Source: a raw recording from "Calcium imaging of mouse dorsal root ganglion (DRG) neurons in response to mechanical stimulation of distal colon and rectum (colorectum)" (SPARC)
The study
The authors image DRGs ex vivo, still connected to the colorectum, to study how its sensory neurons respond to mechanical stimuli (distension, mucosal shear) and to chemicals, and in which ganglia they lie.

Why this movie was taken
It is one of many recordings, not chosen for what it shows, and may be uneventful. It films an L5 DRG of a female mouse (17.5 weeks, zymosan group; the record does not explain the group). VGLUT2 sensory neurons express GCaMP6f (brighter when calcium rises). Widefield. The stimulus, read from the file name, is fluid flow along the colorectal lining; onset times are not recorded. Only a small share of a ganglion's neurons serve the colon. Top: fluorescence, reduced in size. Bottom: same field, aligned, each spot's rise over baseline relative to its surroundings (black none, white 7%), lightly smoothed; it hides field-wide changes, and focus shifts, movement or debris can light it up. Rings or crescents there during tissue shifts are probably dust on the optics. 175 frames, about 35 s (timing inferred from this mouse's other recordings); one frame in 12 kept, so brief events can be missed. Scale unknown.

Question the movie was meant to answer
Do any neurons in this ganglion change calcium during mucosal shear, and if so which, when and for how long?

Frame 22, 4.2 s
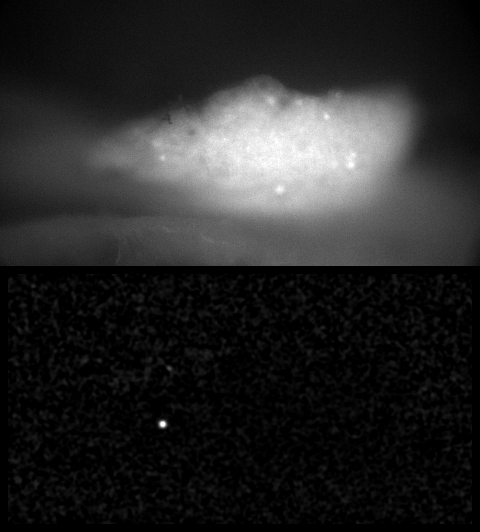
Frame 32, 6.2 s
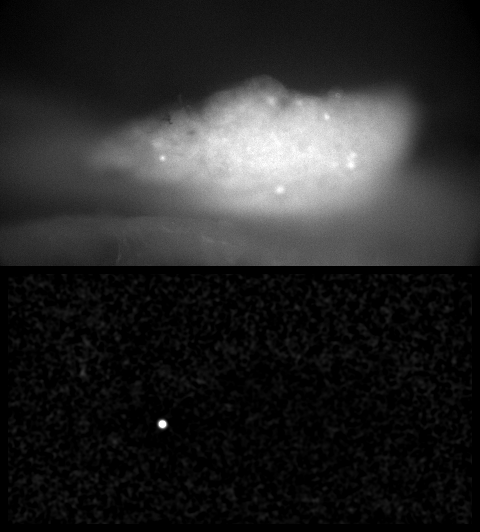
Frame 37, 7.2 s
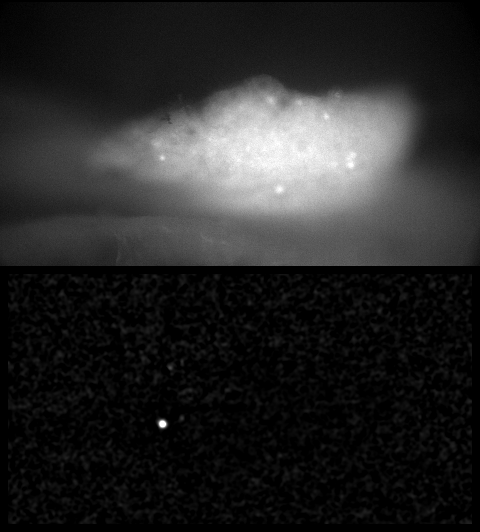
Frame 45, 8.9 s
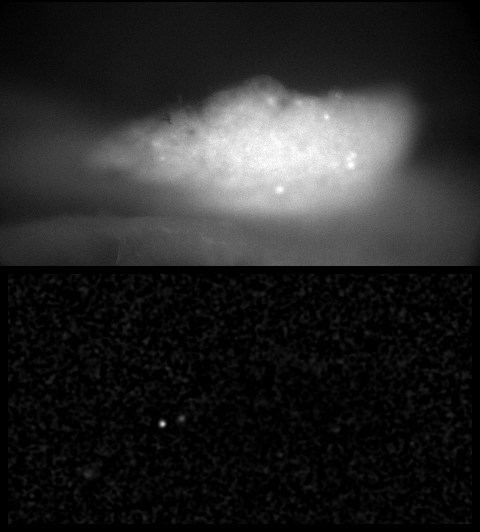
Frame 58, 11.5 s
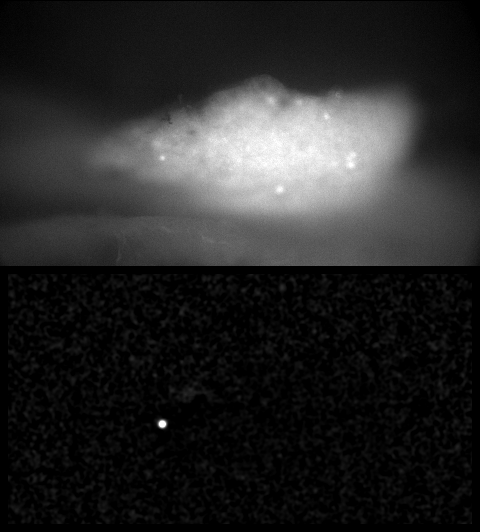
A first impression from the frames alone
One L5 neuron gives two calcium responses lasting seconds, though shear responders are hardly expected in this ganglion. Frames: a round, fixed spot rises from 3.6 s to about 29% above adjacent tissue, falls to about 4% near 9.9 s, rises again to about 27% near 12.3 s and clears by 19.1 s, while the other bright somata stay steady. Established: in a comparable pelvic-nerve preparation few colorectal neurons lay in L5 and those answered noxious distension, not shear (PMC6513768). Inference: it could be an unusual shear responder, a distension-type afferent sensitised in this zymosan-group mouse, a non-colonic neuron with a damaged axon firing ectopically, or a spontaneous burster. Each reading has different consequences, and without stimulus times the movie cannot choose.

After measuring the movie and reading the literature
One sensory neuron fires before detected tissue movement
In a mouse spinal sensory ganglion filmed during a colon-flow test, one nerve cell gave two multi-second calcium bursts; the first began about 2.4 s before any clear tissue movement, so firing unrelated to the flow is slightly favoured, but the flow's real start time is unknown and a response to it cannot be excluded.

What decides between the readings is missing: the flow onset time and a second flow or no-flow trial in this focal plane. Without them the cause of this activity is untested.

The activity itself is real. In one of one shear trial in this plane, a soma-sized spot near the tapered end of the ganglion leaves baseline at 3.6 s, reaches 27% above its surround at 5.4 s, falls to 4% at 9.9 s, climbs to 24% at 12.3 s and is near baseline by about 19-20 s, with a small third event at 28 s. None of 759 other positions exceeded 5%, 13 of 13 other bright spots stayed flat during the bursts, and the rise is visible in single unsmoothed frames. A second cell becomes active at 22 s.

Tissue movement offers a rough stimulus clock. The files appear motion-corrected, leaving stepping black edges that follow the published 5-s pressure steps in the distension movie. In the shear movie the first sustained displacement is at 6.0 s, 2.4 s after the neuron began. That resembles the first movement in both distension movies (5.8 s) and one other shear movie (5.2 s), and suggests that the first burst was not evoked by flow.

The evidence against this is substantial. Across four shear movies the clock agrees in only two: movement appears at 10.5-12.5 s in the deeper layer of this ganglion and at 1.6 s in an L6 ganglion. In this ganglion a cell began before movement in two of two shear trials, but in neither of two distension trials. Both facts would fit flow that starts before the ganglion visibly moves. A drift of about 0.05 px around the onset is no larger than drifts before the pressure steps.

During distension in the same plane the neuron was silent, where a signal one fifth as large would have shown. This makes a sensitised distension afferent unlikely, but it fits both a shear-only neuron and a cell firing intermittently on its own. Five L5 cells in two mice start at five different times, which mildly favours activity unrelated to flow.

I put ongoing or ectopic firing at about 55% and a shear-only L5 afferent at about 25%. Spontaneous ganglion transients are known. The nearest paper found 7 of 791 colorectal neurons in L5, all high-threshold distension cells; tracing also finds few there. What remains new is one cell with a shear-trial-only pattern whose colonic link is unproven. The source paper covers 12 male mice. The practical lesson is modest: such cells need a no-flow control before they count as responders.

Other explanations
1. Shear-only (mucosal-class) L5 colonic afferent, about 25%. For: active in 1 of 1 shear trial and silent in 1 of 1 distension trial in the same plane, the published mucosal definition; points (a) and (b) against the lead. Against: starts before displacement; shear responses are usually below 2 Hz and resolvable as single spikes in the paper, while A shows smooth 5-7 s plateaus (weak at 5 frames/s); L5 shear neurons were 0 of 7 in the earlier survey.
2. Response to unrecorded handling or colon contraction before flow, about 10%. No sustained displacement at 3.6 s; not excluded.
3. Distension-type afferent sensitised by zymosan, about 3%. Against: below 2% in same-plane distension with clear pressure steps.
4. Focus, movement, debris, camera or processing artefact, about 2%. Against: fixed centroid, flat surround, steady neighbours, silent pixel in 3 of 3 sister movies, visible in raw frames.
5. Glial or non-spiking calcium rise, about 5%. The label is neuronal; decays of 1.3-1.5 s are compatible with the paper's 1.31 s single-spike duration, a different measure.

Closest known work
Nearest: PMC6513768 (opened in passages): same lab, colorectum-pelvic nerve-DRG, GCaMP6f. 7 of 791 colorectal neurons in L5, 7 of 7 high-threshold muscular. Left as new: one L5 cell active in a shear trial and silent in same-plane distension, in a zymosan-group female; its link to shear or to the colon is unproven.
PMC7991386 (opened): same stimuli; defines mucosal neurons as shear-positive, distension-negative; no L5-only class breakdown in the text read.
PMC11017743 (opened): in vivo L4 DRG, spontaneous calcium activity in 10.2% of neurons in controls and 31.5% one day after CFA; lidocaine on the nerve blocked 91.9% of transients in CFA mice. Same kind of event if A is spontaneous; differs in GCaMP6s, in vivo, hind-paw inflammation.
PMC6529466 (abstract only): spontaneous activity in rat lumbar DRG after nerve injury.
PMC11263295 (opened): tracing from distal colon, mostly L6, a few scattered in L5; anatomy only.

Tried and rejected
Sharpness as focus proxy: window included A. Two planes recorded at once as a check: rejected for the shear pair, as edge steps differ (6.8 vs 10.7 s). Nearly the same pixel active in mouse 20200608: not a camera defect, since A's pixel is silent in three sister movies and time courses differ. Registration toggling during 10-16 s: too small for a 20% change, nearby spots flat. A fixed pre-stimulus period of about 5 s for all shear trials: rejected, as the L6 movie steps at 1.6 s. L6 movie as positive control for flow-locked responses: movement too large. Sixth candidate cell (mouse 20200608, x99, y146): failed the threshold. A second pre-movement hit near x187, y129, and similar weak ones in the sister movies, were at 2.4-2.8% and lie in the zone of the dust crescent, so not counted.

